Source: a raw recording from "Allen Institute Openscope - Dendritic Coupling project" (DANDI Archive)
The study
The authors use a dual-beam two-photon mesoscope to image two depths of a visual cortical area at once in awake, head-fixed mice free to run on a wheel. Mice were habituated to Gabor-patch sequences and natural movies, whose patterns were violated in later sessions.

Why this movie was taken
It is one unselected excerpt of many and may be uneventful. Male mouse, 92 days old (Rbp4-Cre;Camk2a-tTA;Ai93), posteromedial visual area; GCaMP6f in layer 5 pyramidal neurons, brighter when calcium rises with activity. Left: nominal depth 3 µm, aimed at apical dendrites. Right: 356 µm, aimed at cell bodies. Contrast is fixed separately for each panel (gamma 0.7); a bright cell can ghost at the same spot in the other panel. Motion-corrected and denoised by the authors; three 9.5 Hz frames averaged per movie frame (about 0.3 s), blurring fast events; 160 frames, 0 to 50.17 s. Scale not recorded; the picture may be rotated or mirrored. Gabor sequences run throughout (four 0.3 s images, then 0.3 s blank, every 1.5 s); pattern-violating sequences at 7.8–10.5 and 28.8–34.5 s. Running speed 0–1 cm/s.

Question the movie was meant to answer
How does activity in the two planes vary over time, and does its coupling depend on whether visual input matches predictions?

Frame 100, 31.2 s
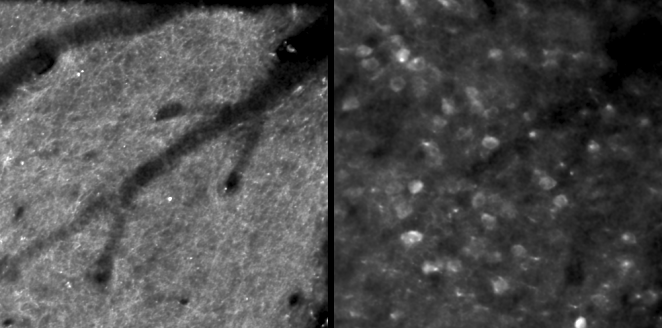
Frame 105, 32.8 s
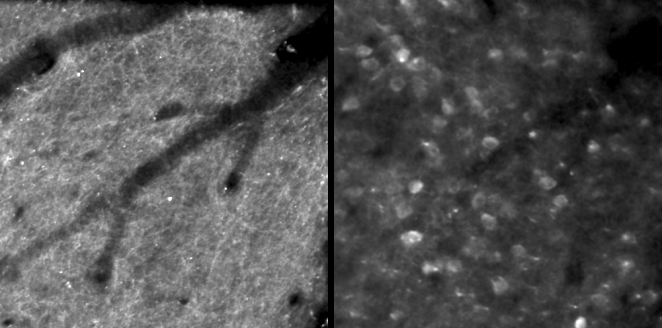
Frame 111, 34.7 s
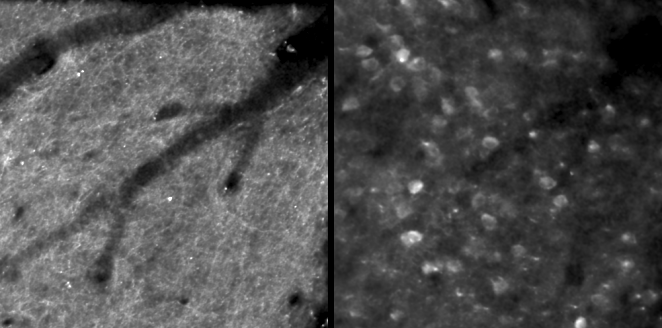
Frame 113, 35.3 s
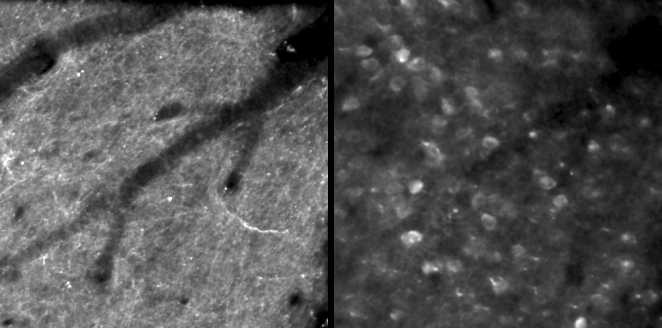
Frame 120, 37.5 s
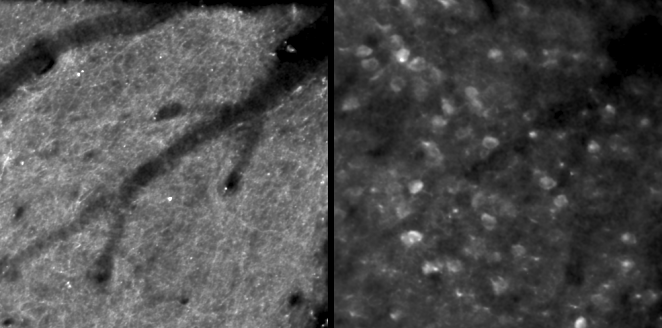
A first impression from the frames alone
One tuft branch may hold raised calcium for about 3 s before it bursts. Frames show: a thin winding branch is faintly traceable from about 32.2 s, in the second violating block, is still visible at 34.4-34.7 s, flares at 35.3-35.7 s, and loses its last trace by about 39 s. The notes explained the faint signal as resting indicator filling, but constant filling should not appear a few seconds before a burst and then disappear. Inference: the branch may have had a slow, low-level calcium rise, for example sustained local synaptic input, NMDA-receptor activity or low-rate spiking, before the large event. A small focus change that brought the branch into and out of this thin plane is the main alternative.

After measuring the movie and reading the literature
Pre-burst dendrite glow is a processing echo
The faint glow that seems to appear in a nerve-cell branch three seconds before it bursts is very probably an echo of the burst itself, spread about 30 camera frames backward and forward in time by image processing, because 141 of 164 dendrite burst groups in six movies are brighter over the frames just before they burst.

The decisive test, the same trace in the undenoised recording, could not be run, so the cause below is inferred. The first reader was right that the branch brightens before it bursts, and right that constant indicator filling cannot explain it. But the brightening is very probably not calcium that came first; it looks like the burst itself, copied backward in time by image processing.

Traced along its length, the branch holds a contrast of 152-163 units through frames 1-101, sits near 200 over frames 104-110, bursts to 1155 at frame 114, and returns to 153-158 after frame 125. Shifted copies of the path stay flat and registration moves by no more than about 0.12 pixel, which argues against noise and sideways motion; depth was not measured.

The shape is the clue. The glow switches on at frames 103-104, ten movie frames before the burst, and off at 125, ten after its last bright frame, at 5.1% of the peak before and 4.9% after. Smearing the burst over ten movie frames (thirty raw frames) fits best of the windows tried. A decaying calcium signal has no reason to be mirror-symmetrical.

Nor is the branch special. All 25 other tuft patches measured in the same burst also stepped up, and the burst at frame 89 has its own halo from 79 to 100. Over six movies 141 of 164 dendrite burst groups are brighter beforehand, against 79 of 164 in an earlier window; cell bodies show it less (147 of 198 against 92). In dendrites the window is ten movie frames at both 9.5 and 11.2 Hz, and a time-locked twelve frames at 11.2 Hz lost in every bootstrap. Movies without violations show it too.

Could excerpting have made it? Three-frame averaging spreads a burst by one movie frame at most, the step does not follow a fixed frame grid as compression might, and my event selector makes no halo from simulated causal bursts.

Some results do not fit neatly. Halo size did not clearly follow burst size (Spearman 0.07). One movie has a weak, uneven halo, 23 of 164 dendrite groups show none, cell-body panels at 11.2 Hz do not separate frame-locking from time-locking well, and some bursts, this one included, rise slightly above the plateau just before onset.

The record says only that the authors denoised the movies. A network using thirty frames either side is recalled, not verified. The nearest paper opened states that such methods use past and future frames and become biased when imaging is slow. What remains is a caution for these six movies: weak signals within three seconds of a burst should be checked in undenoised data.

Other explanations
1. Slow dendritic calcium rise (local synaptic or NMDA-receptor activity, low-rate spiking), about 3%. For: glow is confined to the branch; slight rise above plateau at 110-111; halo size does not clearly follow peak. Against: onset at -10 and end at +10 frames, similar halo in 141/164 dendrite burst groups and weaker in cell bodies, window set by frame count in dendrites.
2. Small focus change, under 1%. For: the plane is thin and near the surface. Against: 48 shifted paths do not change and registration is steady; it would not pick out the pixels about to burst. Depth itself was not measured.
3. Constant indicator filling: explains only the base contrast of 152-163, which may include background texture, not the step of about 45 units.
4. Response to violating sequences, under 1%. The block began at 28.8 s, the step at about 32.2 s; the halo is also in the two movies with no Gabor violations, rec_15985675 (29/38) and rec_15985114 (39/44).
5. Noise: excluded for the target, about 4-5 SD of shifted paths.
6. Excerpting, averaging and compression. Three-frame averaging spreads a burst by at most one movie frame, so it cannot make a ten-frame halo. A compression grid would tie the step to fixed frames; instead the steepest step is at -9 in all nine subsets of onsets sorted by frame number modulo 10, 12 or 15. The uncompressed original was not compared, so about 1% remains. Event selection was tested by simulation and makes no halo.
7. Another temporal step by the authors (for example smoothing during motion correction), about 4%: would look the same; cannot be separated from the denoiser here.

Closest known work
Nearest opened: PMC10555843 (passages), the SUPPORT paper. It states that DeepInterpolation and DeepCAD-RT predict the current frame from past and future frames and become strongly biased when imaging is slow relative to the signal. Same: a route for a later event to enter an earlier frame. Differs: voltage imaging; the passages read show no fixed-width halo before dendritic calcium bursts. Left as new: only the measured size and width of the halo in this dataset.
PMC9931589 (opened, passages): DeepCAD-RT says adjacent frames must have nearly identical signal. Same limitation, no pre-burst halo in passages read.
PMC12552699 (opened, passages): FAST says methods using adjacent frames need high-resolution imaging to prevent over-smoothing and artifacts. Same class of problem, different method.
PMC8833814 (DeepInterpolation; tried, not in the open collection): the likely denoiser; its 30-frame window is recalled, not verified.
PMC6974354 (opened, passages): layer 5 tuft calcium in awake mouse V1 is mostly widespread and correlated, branch-specific events rare. Bears on the biological rival; no 3 s pre-burst plateau in passages read.
PMC10192216 (opened, searched for denoising terms only): earlier OpenScope dendrite and soma dataset.
PMC10335829 (opened, searched for denoising terms only, no match).

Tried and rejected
Difference images against the movie median did not show the glow clearly; the path trace did. A first correlation of the pre-window change with the burst pattern (0.55) was discarded because its baseline overlapped and vessel edges had changed; with a disjoint baseline, high-pass filtering and the upper vessel region excluded it is 0.37. My earlier wording 'nearly every burst group' was too strong: 141 of 164 dendrite and 147 of 198 cell-body groups. A two-level step fit gave -5 and -4 for the two panels of rec_15985827, where the halo is small and uneven. Trailing-edge positions in cell-body panels scatter from 7 to 14 frames because ordinary calcium decay overlaps them; not used as evidence. A test that halo size follows peak size did not support it. Patches within one burst are not independent, so they were grouped by onset frame; groups within a movie are not fully independent either.

